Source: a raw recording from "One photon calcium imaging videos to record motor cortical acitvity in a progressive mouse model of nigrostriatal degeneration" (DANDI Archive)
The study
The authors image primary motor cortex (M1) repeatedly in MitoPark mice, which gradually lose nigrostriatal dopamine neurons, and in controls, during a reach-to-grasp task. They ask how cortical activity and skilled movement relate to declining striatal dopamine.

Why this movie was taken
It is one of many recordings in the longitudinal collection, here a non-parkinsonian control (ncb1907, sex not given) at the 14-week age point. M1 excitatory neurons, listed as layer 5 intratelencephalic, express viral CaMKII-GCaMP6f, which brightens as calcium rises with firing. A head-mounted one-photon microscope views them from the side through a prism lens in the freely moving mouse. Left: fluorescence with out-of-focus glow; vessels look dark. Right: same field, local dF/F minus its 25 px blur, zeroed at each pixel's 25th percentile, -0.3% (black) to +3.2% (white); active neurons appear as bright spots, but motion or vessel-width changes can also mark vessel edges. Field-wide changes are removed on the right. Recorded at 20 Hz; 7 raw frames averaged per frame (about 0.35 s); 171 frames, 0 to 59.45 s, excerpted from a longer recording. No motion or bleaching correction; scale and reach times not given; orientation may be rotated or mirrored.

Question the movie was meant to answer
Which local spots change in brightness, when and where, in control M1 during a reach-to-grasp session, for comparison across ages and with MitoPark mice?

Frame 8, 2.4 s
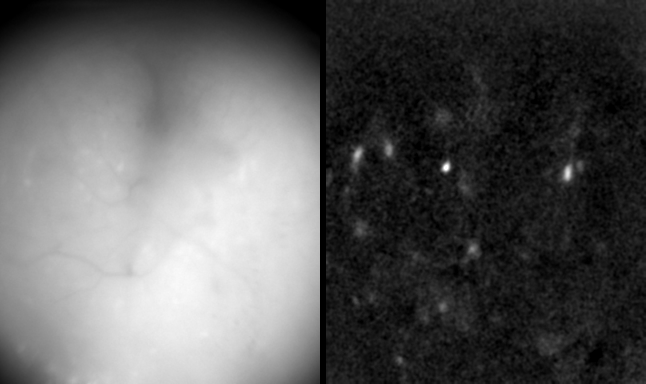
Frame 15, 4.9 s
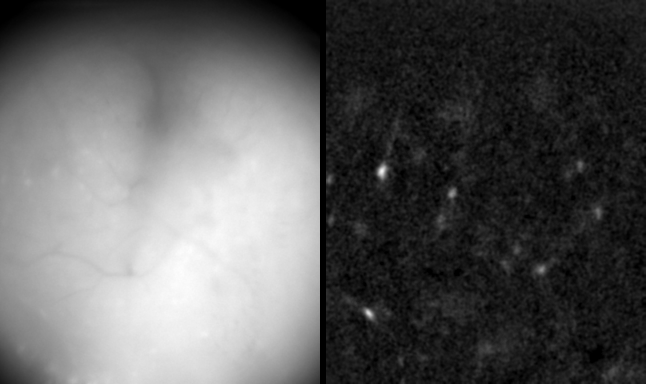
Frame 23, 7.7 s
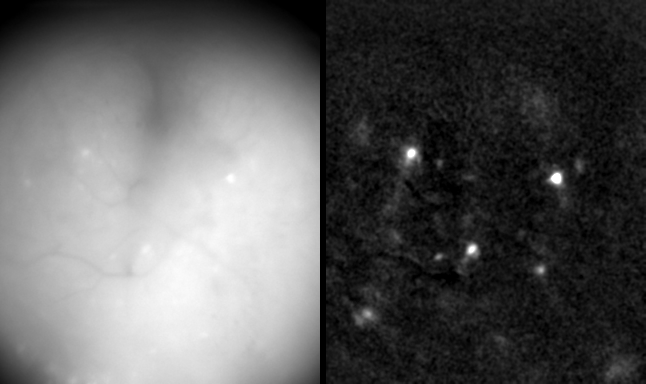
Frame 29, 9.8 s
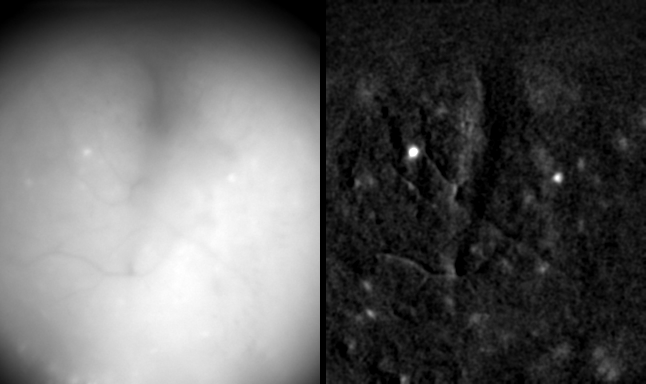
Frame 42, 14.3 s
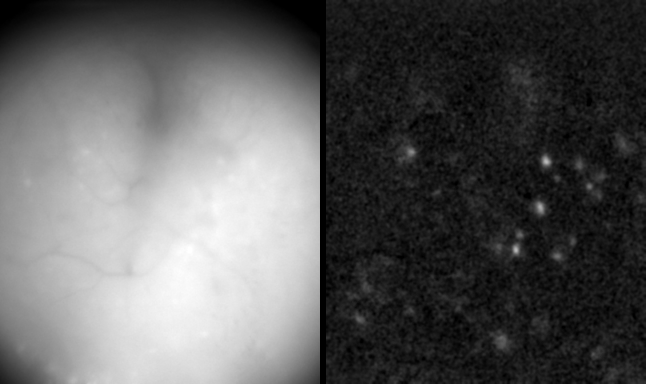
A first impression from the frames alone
Possible slow switch in which neurons are available: most of the early group drops out at about 9 to 23 s and returns after about 23 to 26 s. By the listed times, the neuron between the branches fires at 2.1 s and not strongly again until 26.2 s. The lateral neuron fires at 4.5 and 31.1 s, the outermost lateral neuron at 2.4 and 24.1 s, and the cell just above the lower vessel at 2.8 and 7.7 s, then only weakly at 29.0 s before 32.9 s. In the gap, the neuron beside the upper vessel branches has its two long episodes and far-side cells lead. The notes treat group recurrence at 2.1 and 32.5 s but not the shared silent interval. Network state, task phase or attention changing over tens of seconds could produce it (inference). One cycle in one minute may be chance.

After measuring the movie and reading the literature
Some motor cortex cells pause together, then return
In one minute from one control mouse's motor cortex, 8 of the 17 spots active in the first six seconds were silent for about 14 seconds and then fired again, more than chance predicts, but why they did so could not be tested.

Behaviour video and reach times were unavailable, so the cause was not tested, and the nearest substitute, image motion, failed when held out.

The silence itself is real. In registered traces, three of the four named neurons have large transients before 9 s, essentially nothing at 9-23 s, and large transients afterwards. The cell above the lower vessel follows loosely, with a small event near 11 s. Across 53 spots, 17 were active at 0.5-6 s. Twelve of those were silent through the gap, 8 of 17 were silent and then returned by 37 s, and five fired in the gap. Independent time shifts give 3.1 on average (P 0.008), or 6 of 14 without named cells (P 0.031), with windows taken from the same clip. Other cells, led by the one beside the upper branches, fire in the gap and then fall quiet (frames).

Tests that search all gap positions disagree. Resemblance of early and later patterns, with the gap different, exceeds chance (omnibus P 0.0025; 0.005 without named cells). Counts of cells that stop and return do not (P 0.07 to 0.66). The silence is also selective only until about 18 s, because at 18-23 s early and other cells are equally quiet. Later blocks use other cells, so a two-state switch is too simple.

Loss of focus is unlikely: sharpness is unchanged, and nearby round cells flash brightly in the gap. Averaging over 0.35 s cannot hide second-long transients, and the fluorescence panel shows the same gap. The excerpt is the weak point: one minute from about 20 holds one cycle.

A change in behaviour or posture remains the most plausible reading (about 50%). The image is displaced most at 9-18 s, and gap cells follow that displacement (r 0.79), but those cells were chosen from the same window. With cells chosen in one period and tested in another, no link was significant (P 0.19, 0.66, 0.62). Chance is about 30%, arousal or network state about 16%. "Availability" was not measured; quiet cells may simply not have been driven.

None of five other movies repeats it clearly, though two were nominally positive at some settings; the same mouse two weeks later was negative. The source preprint reports grasp-aligned modulation and clusters, but not this in the passages read. Slow, opposed groups linked to arousal are established (PMC6458908). What remains is one further example from one mouse, to be settled with full-session traces and video.

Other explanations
1. Chance overlap of sparse, bursty cells, about 30%. For: one cycle, picked after viewing; scanned silence counts P 0.07-0.66; no clear repeat in 5 movies. Against: omnibus recurrence P 0.0025 and fixed-window count P 0.008. Circular shifts keep each cell's own bursts and gaps.

2. Arousal or network state without a behaviour change, about 16%. For: slow anticorrelated groups tied to pupil are published (PMC6458908), and displacement does not predict activity when held out. Against: nothing here measures arousal, and image motion did change in the gap.

3. Focus shift or motion artefact, about 3%. For: 15 of 20 frames displaced more than 0.2 px lie at 8-17.2 s, and the resting contrast of most early cells falls by about 0.1-0.4% in the gap. Against: mean sharpness is unchanged (2.167, 2.176, 2.121), round cells such as 85,153 and 112,111 flash in the same region, and silence outlasts the motion.

4. Processing, about 1%. The 7-frame (0.35 s) average cannot hide transients lasting about 1 s or more; the per-pixel percentile is constant in time; the left panel, without blur subtraction, shows the same gap. Brief weak events could be missed. The single-plane side view cannot create timing, though overlapping out-of-focus cells may mix into an ROI.

5. Excerpting: one minute of about 20 can make an ordinary fluctuation look like a switch. This cannot be excluded and supports rival 1.

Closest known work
Nearest: PMC6458908 (opened, keyword passages). Infraslow firing in mouse cortex; many neurons are anticorrelated with the population at slow but not fast scales, linked to pupil. Same: timescale and opposite groups. Differs: electrophysiology, with head-fixed pupil recordings, not freely moving M1 imaging. What is left as new: only one further example, in M1 of a freely moving mouse.

PMC13252005 (opened, source): up-, down-modulated and clustered M1 neurons. Same: sets with opposite relations to behaviour. Differs: ±1 s around grasp, not 10-20 s blocks.

PMC5766587 (opened): two anticorrelated ensembles in isolated mouse S1. Differs: in vitro, split by layer, clearest at several seconds; the early set here is not spatially clustered (P 0.45).

PMC10601372 (opened, keyword passages): M1 L5 IT cells during a head-fixed lever pull; trial-based.

PMC6811620 (not opened; search abstract only): context-dependent layer 2/3 coding.

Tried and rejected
- Scanned counts of ROIs active, silent, then active: not significant.
- Held-out link between cell sets and image displacement: not significant in 3 of 3 tests.
- General link of displacement to population pattern: 1 of 6 movies for displacement, 3 of 6 for frame step at P < 0.05, the main movie in neither.
- Spatial clustering of the early set: 136 against 139 px, P 0.45. Its median x is lower than the gap set's (P 0.039, uncorrected).
- Strict two-state switch: rejected, as other cells dominate near 44 s and 49-57 s, and full-minute PC1 is led by the burst near 44 s.
- A silence specific to early cells for all 14 s: rejected, as 18-23 s is quiet for all.
- Focus loss and display processing.

